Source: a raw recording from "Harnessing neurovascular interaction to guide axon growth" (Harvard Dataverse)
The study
The authors grow human brain endothelial cells (hCMEC/D3) and GFP-labelled human brain pericytes as microvessels in collagen/hyaluronan gels, and ask whether vessels can direct axon growth. No neurons are described in this assay.

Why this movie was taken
It is one of several stage positions in device 5, recorded to develop a barrier assay. 4-kDa FITC-dextran is pumped through the gel, outside the vessels (3 µL/min by file name). Grey is 488 nm fluorescence: GFP (bright cells) and dextran (diffuse) share one channel; endothelial cells are unlabelled, and cells or lumens that exclude dye would look dark. Single confocal plane, 1.24 µm/pixel, 76 frames about 40 s apart, 0 to 54.0 min, with pauses after frames 46, 52, 60 and 68. The field starts about 79 min into the session; perfusion onset is unrecorded. Gel about day 6; culture condition unknown; no thrombin is mentioned for this file. The movie is not registered, so cells may shift or leave the plane; the view changes abruptly at frames 53 and 54, and horizontal seams are scan artefacts. The field need not contain a lumen.

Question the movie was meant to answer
How does dextran fluorescence in the gel, and within any vessel lumen in the plane, behave over time?

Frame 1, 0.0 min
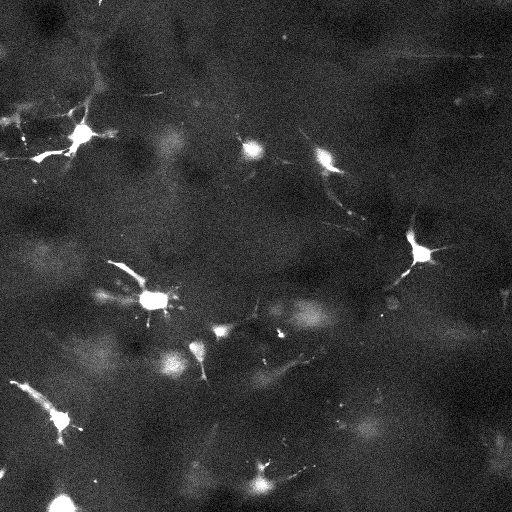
Human brain pericytes, labelled with GFP, share a soft collagen/hyaluronan gel with unlabelled brain endothelial cells. In the brain, endothelial cells joined by tight junctions line the capillary lumen, and pericytes wrap the outer wall, where they help stabilise the vessel and its barrier. The experiment delivers 4-kDa FITC-dextran from the tissue side. A tracer this small should move readily through the hydrated matrix but cross intact cell membranes poorly, so a sealed lumen would stay darker than the gel while a leaky one would fill.

After about six days in the gel, the pericytes are spread and anchored in three dimensions. Several have compact bodies with branched, tapering processes, and one bears a long thick arm plus many short protrusions, probably gripping and probing matrix fibres. Others are rounder, and blurred cells lie above or below the plane. The pericytes are scattered rather than lined up along an obvious tube, so this plane shows no clear vessel. The soft dark patches between them lack a wall-like edge; they could be unlabelled cells, out-of-plane lumens or uneven background.

The gel is dim compared with the cells. Little dextran has probably arrived, but one frame cannot separate tracer from background and out-of-focus GFP.

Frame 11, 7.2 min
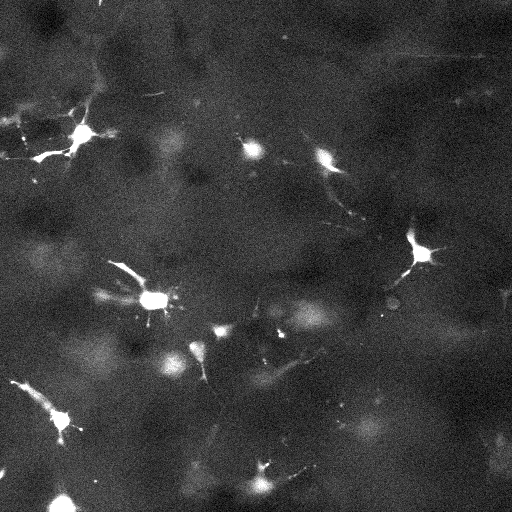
The gel is slowly filling with dextran while the pericytes sit still. Matrix brightness climbs by about 15% over these seven minutes, in small steps from frame to frame and by a similar proportion on both sides of the field, so no front is evident. Blurred pericytes, whose light is mostly out-of-focus GFP, gain proportionally less than the gel. That fits tracer added between the cells better than a general rise in signal, although the shared channel prevents a clean separation.

The pericytes hold their positions and overall shapes. The cell with the thick arm keeps that arm and its short protrusions, with no clear extension or withdrawal. That fits cells already anchored in the matrix; in 3D gels, remodelling of major processes usually takes tens of minutes to hours. Some fine processes fade while others sharpen, including the slender cell below the central group. Such mixed changes without movement of the cell bodies more likely reflect a slight focal shift than growth or retraction.

The dark patches stay in place, so they are not just noise, but they still lack a wall-like edge and cannot be read as sealed lumens.

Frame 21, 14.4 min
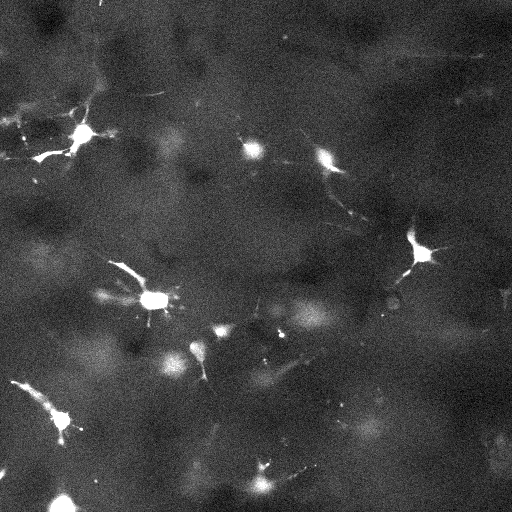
The gel keeps taking up dextran at about the same slow pace, and the pericytes stay anchored in it. The matrix gains another 13% or so in brightness across the whole field, without an advancing edge. Out-of-focus pericytes again gain proportionally less, which favours tracer in the matrix over focal drift or a general change in light. A small tracer spreading through porous gel from a slowly strengthening supply would do this.

No cell body moves, and the thick-armed cell keeps its major processes for a second seven-minute interval, so perfusion has caused no visible rounding or withdrawal. The slender central cell's trailing process fades while a faint filament beyond the thick-armed cell becomes easier to see. Such mixed changes among stationary cells still favour slow focal drift over growth or retraction.

Several dark patches, including those near the upper-left branched pericyte, persist. They would fit unlabelled cells or spaces that exclude dye as the surrounding gel fills, but none has a continuous wall or tube shape, so this is not evidence of a sealed lumen.

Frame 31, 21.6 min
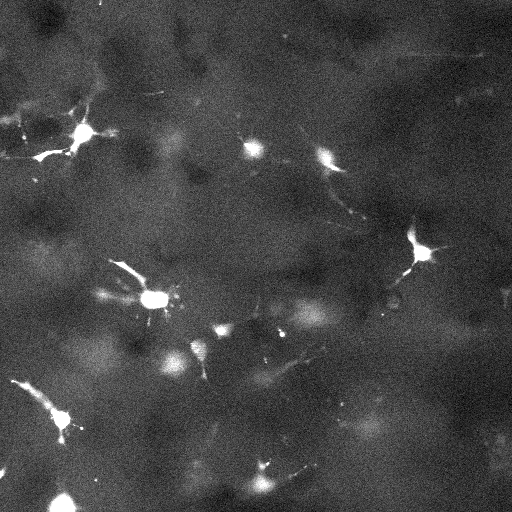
Dextran continues to build up in the gel, and the pericytes remain anchored. The matrix brightens by a further 15% or so in this third seven-minute interval, so it is now about half as bright again as at the start, still rising on both sides without a front. Cell bodies and main arms hold their places. The thick-armed cell's short protrusions now look more like separate dots, and the branched pericyte's finer processes are fainter; with stationary bodies, continued focal drift explains this better than retraction.

The dark patches near the branched pericyte and beneath the thick-armed cell persist, at roughly the same fraction of the gel's brightness as before. A 4-kDa FITC-dextran diffuses in water at about 1.5 × 10⁻⁶ cm²/s (PMC3821608), or roughly 100 µm in a minute, and gel would slow it only partly. Slow filling of ordinary matrix would therefore not keep patches this size dark for over 20 minutes. Dye-excluding cells or spaces are possible, probably partly out of plane because the patches brighten along with the gel, but uneven out-of-focus light could look the same. No patch has a traceable wall, so barrier function remains untested here.

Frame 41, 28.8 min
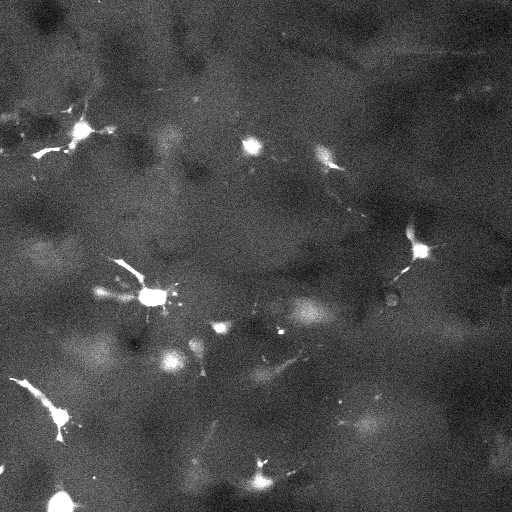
The gel around the stationary pericytes gains a little more dextran, about 7% in brightness, and unlabelled structures show as darker shapes against it. A narrow dark band in the upper part of the gel, well above the two central pericytes, has become easier to trace, and a thin one lies right of the thick-armed cell. Elongated endothelial cells or sprouts that exclude dye would look like this, though a dark strip without two walls is not a demonstrated lumen. Both tracer around them and a change of depth probably help them emerge.

The depth change is plain early on. At about 22.3 min all the pericytes shift together by 4 to 5 µm, so the gel or stage moved rather than the cells migrating. In that one frame the right-hand pericyte, the upper central cell and the slender cell beneath the central group dim sharply, and 40 seconds later the first recovers fully and the other two in part. Loss and return this fast is focus, not retraction, and it explains why the upper central cell's trailing process is now fainter.

Near the lower arm of the right-hand pericyte, the dark rim around a small round body is clearer against its brighter centre. It may be a rounded cell or debris; its identity and any dye entry are unresolved.

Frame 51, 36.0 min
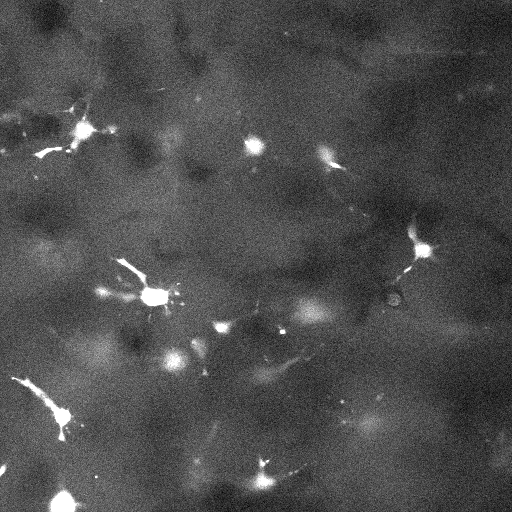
The gel is still gaining dextran rather than resting at a steady state. Matrix brightness rises by about 15% over these seven minutes, on both sides of the field and without a front, so the supply outside the cells is still strengthening. The unlabelled dark shapes persist, and a short curved strip beside the small round body is now easier to see. It could be part of a dye-excluding endothelial cell, but it lacks paired walls. The round body keeps its dark rim and its centre does not clearly brighten, so it shows no measurable dye entry.

The pericytes drift about 2 µm sideways together, keeping their main arms, so the gel or stage moved. At about 33 min, just after a recording pause, the upper half of the view briefly shows other pericytes, and a blurred cell near the lower right sharpens into a branched one. Both revert in the next frame. Cells lying at another depth are the likeliest explanation, and they show how much of the population lies outside this plane.

The upper central cell's trail fades further, again with its body in place, which fits continued focal drift better than retraction.

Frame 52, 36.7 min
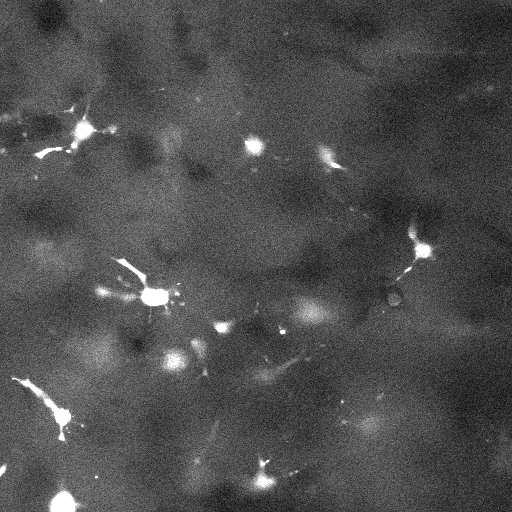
The pericytes and unlabelled cells do not visibly change over these 40 seconds. Bodies, main arms and fine processes match the previous frame as closely as other neighbouring frames match each other. The faint dots of the upper central cell's trail and the weak link from the small neighbouring cell differ only within the noise, so neither regrowth nor withdrawal can be claimed. Anchored cells in a gel would be expected to look this still on such a short timescale.

The gel is brighter by only a percent or two, in line with the slow gain of the preceding minutes. One such step cannot by itself be told from noise, but it belongs to a rise that has nearly doubled the matrix brightness since the start. Dextran is therefore probably still accumulating.

The dark band in the upper gel and the rim of the small round body persist without paired walls or a brightening centre, so no leak into a lumen is shown.

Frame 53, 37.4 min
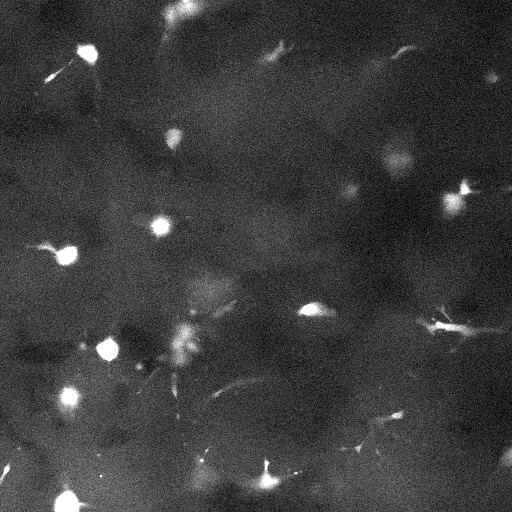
A different group of pericytes now fills most of the view, so this is a change of imaging position, most likely depth, rather than a response of the cells. The thick-armed, branched and right-hand pericytes are gone in the first frame after a recording pause, while cells along the bottom edge, including the one with the upright process, remain almost in place. Cells could not migrate or remodel so selectively in a minute or two. The frame joins two views partway through its scan, and its upper cells are the ones that appeared briefly about four minutes ago, in the same positions. That repeat at the same place fits a second layer of pericytes above or below the usual plane.

These pericytes fit the same mixed population: several have compact bodies with one short process, one is stretched and branched at the right, and others are blurred by depth. They are still scattered, tracing no obvious vessel.

The gel looks darker here, but that cannot be read as dextran clearing, because most of it is different gel. A dark patch beside a bright rounded pericyte lacks a clear wall, so no lumen is shown.

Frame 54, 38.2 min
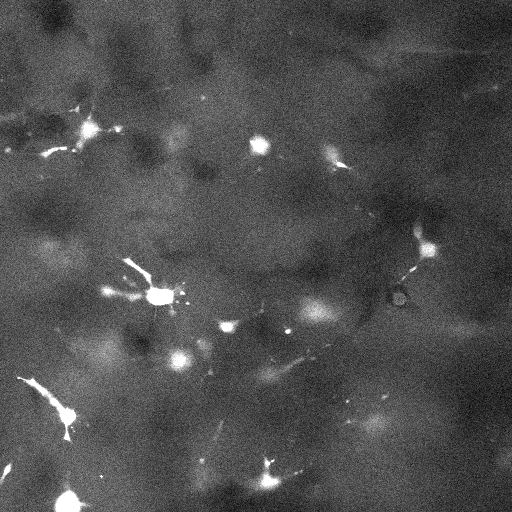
The original pericytes are back with their main shapes intact, so nothing happened to the cells while they were out of view. The thick-armed cell still has its long arm and its cluster of short protrusions, seen partly as dots. The branched and right-hand pericytes also return in the arrangement described before. Cells could not leave and rebuild such individual shapes within 40 seconds, so the last frame briefly sampled other gel.

All the cells sit about 6 µm to one side of where they were before the excursion, and the right-hand pericyte is dimmer with blurred side processes. Movement shared by every cell points to the gel or stage, and the dimming to a slightly different depth.

The gel looks brighter than in the last frame, but that frame showed a different region, so this is no dextran influx. Against the last frame of this same gel, before the pause, matrix brightness is unchanged. The small round body keeps its dark rim, and its centre does not stand out as newly filled. Dark patches again surround the branched pericyte, but without paired walls.

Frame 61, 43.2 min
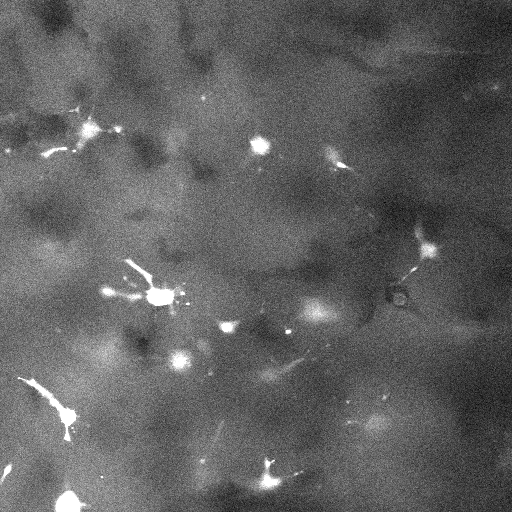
Dextran is now entering the gel much faster. The matrix brightens by nearly 40% in these five minutes, as much as it gained in the preceding twenty. The rise is steeper on the branched and thick-armed pericytes' side, at about 45%, than beyond the right-hand pericyte, at about 20%. The side-to-side difference has therefore grown, which means tracer is arriving first from the thick-armed cell's side, as a broad slope without a sharp edge. Blurred pericytes brighten proportionally less and stand out less, so tracer added between cells fits better than a general signal increase or focal shift. A stronger supply or flow through the gel could cause the change in pace; the movie does not record which.

The unlabelled structures exclude this tracer and show up by contrast. The dark band in the upper gel sharpens, and tapering dark extensions are clearer beside the small round body's rim. That favours a dye-excluding cell, possibly endothelial, over debris. Its centre hardly changes while the gel beside it brightens, so neither a lumen nor a leak is shown.

The pericyte bodies keep their positions. The right-hand pericyte and the slender cell beneath the central group grow dimmer, most likely leaving focus.

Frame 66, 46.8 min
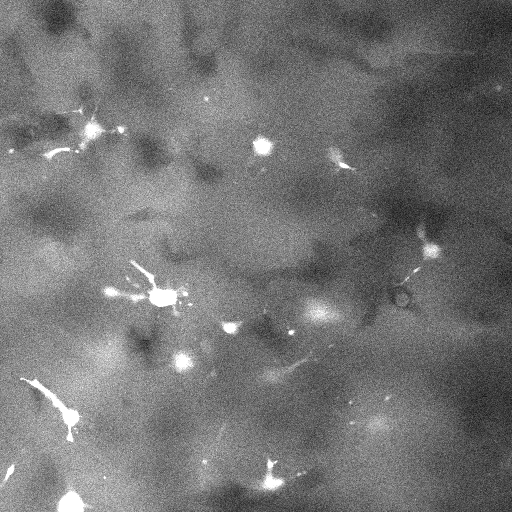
Dextran pours into the whole gel at this stage. Matrix brightness rises by about 30% in under four minutes, and the gel beyond the right-hand pericyte now gains as much in proportion as the branched and thick-armed pericytes' side, though it stays darker. The incoming tracer has therefore reached across the field, still as a broad slope rather than a sharp front. Free diffusion of a 4-kDa dextran (about 1.5 × 10⁻⁶ cm²/s in water; PMC3821608) would need roughly a quarter of an hour to cover half a millimetre, so slow flow through the gel probably helps.

The patch beneath the thick-armed cell and those around the branched pericyte stay darker than the gel but brighten almost in step with it. Light from tracer-filled gel above and below would do this to a dye-excluding cell, and so would partial entry, so the patches' identity is no clearer. The small round body's extensions look broader and less crisp, and its centre gains less than the gel around it, so no lumen or leak is shown.

The pericytes keep their main arms as tracer accumulates. A fine upright process on the branched pericyte is visible again while the thick-armed cell's short protrusions blur, and all the cells jog sideways together, so focus and stage shifts continue.

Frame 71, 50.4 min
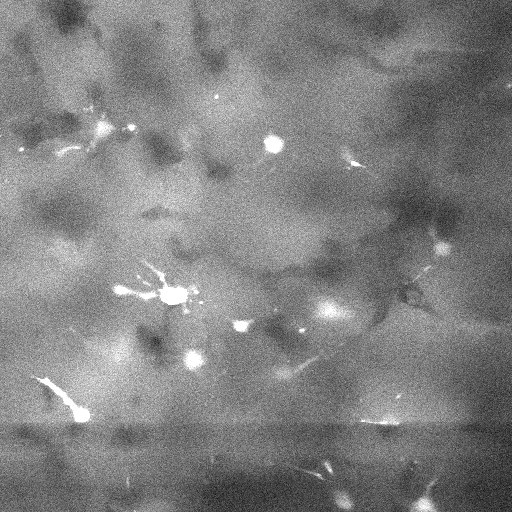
Dextran filling now catches up on the far side of the gel. Over the first three minutes of this interval the matrix beyond the right-hand pericyte brightens by about 40%, while the branched and thick-armed pericytes' side gains only about 15% and levels off. The side-to-side difference shrinks back towards its starting value. Tracer reaching one side first and the other later is a broad concentration wave crossing the field, although it has no sharp edge.

Unlabelled structures continue to exclude it. The small round body now reads as the centre of a dark, tapering cell with several extensions, which strengthens the case for a living, possibly endothelial cell over debris. Its dark parts fit cytoplasm closed to tracer. The centre stays near gel brightness, so it could be a dye-containing vacuole or light from gel above and below; neither is a demonstrated lumen.

The thick-armed cell's upper arm thins gradually while the branched and right-hand pericytes dim. All bodies shift together by about 13 µm, so focal drift explains this better than retraction. The lower pericytes' sudden replacement, including the long cell's missing foot, is another view joined at a scan seam, so the darker gel there is not dextran loss.

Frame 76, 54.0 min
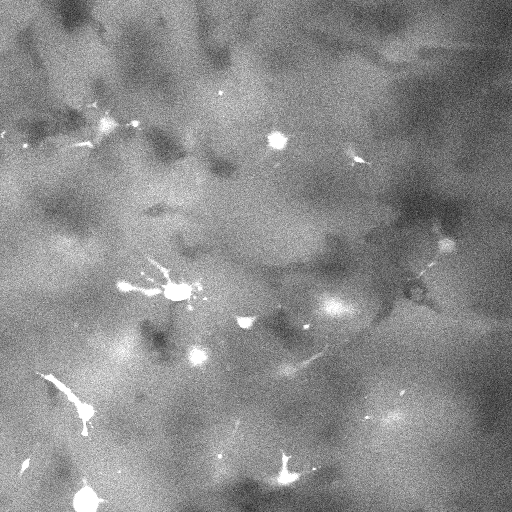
Dextran in the gel has levelled off. Matrix brightness is flat for the last three minutes, on both sides of the field, at more than four times its starting level. The branched and thick-armed pericytes' side remains nearly twice as bright as the gel beyond the right-hand pericyte, but it was so at the start too. Uneven depth or illumination may therefore account for much of that difference. The better evidence for direction is timing: the near side reached half of its fast rise about three minutes before the far side, roughly half a millimetre away. Continued supply balanced by spread and outflow could hold the plateau.

The unlabelled structures still stand darker than the gel. The tapering dark cell keeps its rim and extensions, slightly softer, and its centre remains near gel brightness; the patch beneath the thick-armed cell stays dark too. Poor entry into cells fits both, but without paired walls neither tests an endothelial barrier, so this field gives no lumen or leak measurement.

The lower pericytes return within 40 seconds, the long cell with its foot intact, confirming that their disappearance was not retraction. All the cells drift together by several micrometres, and the branched pericyte's lower process looks shorter while its body stays put, more likely leaving focus than withdrawing.

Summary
Pericytes (GFP) and unlabelled endothelial cells share a gel. Dextran supplied outside the vessels should spread through the matrix while intact cells, or sealed lumens, exclude it. The gel brightened from the first minutes, slowly and on both sides, and had nearly doubled by 36.7 min. From about 39 min it filled faster, first on the branched and thick-armed pericytes' side and about three minutes later beyond the right-hand pericyte, then stayed flat from about 51 to 54 min at more than four times its starting brightness. Out-of-focus pericytes gained proportionally less, so added dextran is the likeliest cause. The wave was broad, without a sharp front. One side ended nearly twice as bright as the other, but that ratio was already present at 0 min. Unlabelled structures emerged as dark shapes, including a tapering cell clear from 43.2 min. Pericyte bodies kept their arrangement while the whole field drifted about 30 µm; changes in fine processes are probably mostly focal. The abrupt view changes were imaging events, most likely of depth.

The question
Partly answered. Dextran fluorescence in the gel rose slowly, then fast, then levelled off: compare 0, 36.7, 43.2, 46.8 and 54.0 min. Three other positions in the same device show the same slow climb and speed up at about 38 min, so the change came from the shared supply. They reach half of their fast rise at about 40 to 42 min and this field at about 44 to 48 min, so this field filled late. The one that does not saturate also levels off. Crossing half a millimetre in about three minutes is faster than free diffusion alone would readily give, so flow probably helped, though the source's distance and shape are unknown. Permeability cannot be given, because perfusion onset is unknown, GFP shares the channel and focus drifted. The lumen half is not answered. Dark bands and patches stayed darker than the gel but brightened roughly fourfold along with it, and none shows paired walls. Dye-excluding cell bodies seen through bright gel would look the same. The movie therefore shows neither an intact nor a leaky barrier.

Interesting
1. Dark strips at 54.0 min run across the mid-gel toward the tapering dark cell, perhaps as a connected endothelial network with few pericytes along it. Confidence is low, since out-of-plane shadows could overlap. A z-stack with CD31 and GFP would test connection, lumens and pericyte contact.

2. The tapering cell holds a round centre that was already brighter than the gel at 0 min and roughly matches it at 54.0 min. The centre gained about as much as the dark rim around it and less than the gel, so there is no sign of tracer entering it in particular. It could be a vacuole (an early step in lumen formation in other endothelial systems; PMC7307772), a dying cell's compartment, or light from other depths. I am fairly confident of the ring, but not of its identity. A membrane dye, a viability dye and red dextran in a z-stack would separate these.

3. The right-hand and branched pericytes dimmed and lost visible processes while the thick-armed cell stayed bright. Focal drift is likeliest: at about 22.3 min the right-hand cell dimmed by nearly a third and recovered in the next frame during a stage or gel jolt. Retraction, bleaching or GFP loss from damaged cells remains possible for the lasting part. Repeated z-stacks with a viability dye, with and without flow, would tell.

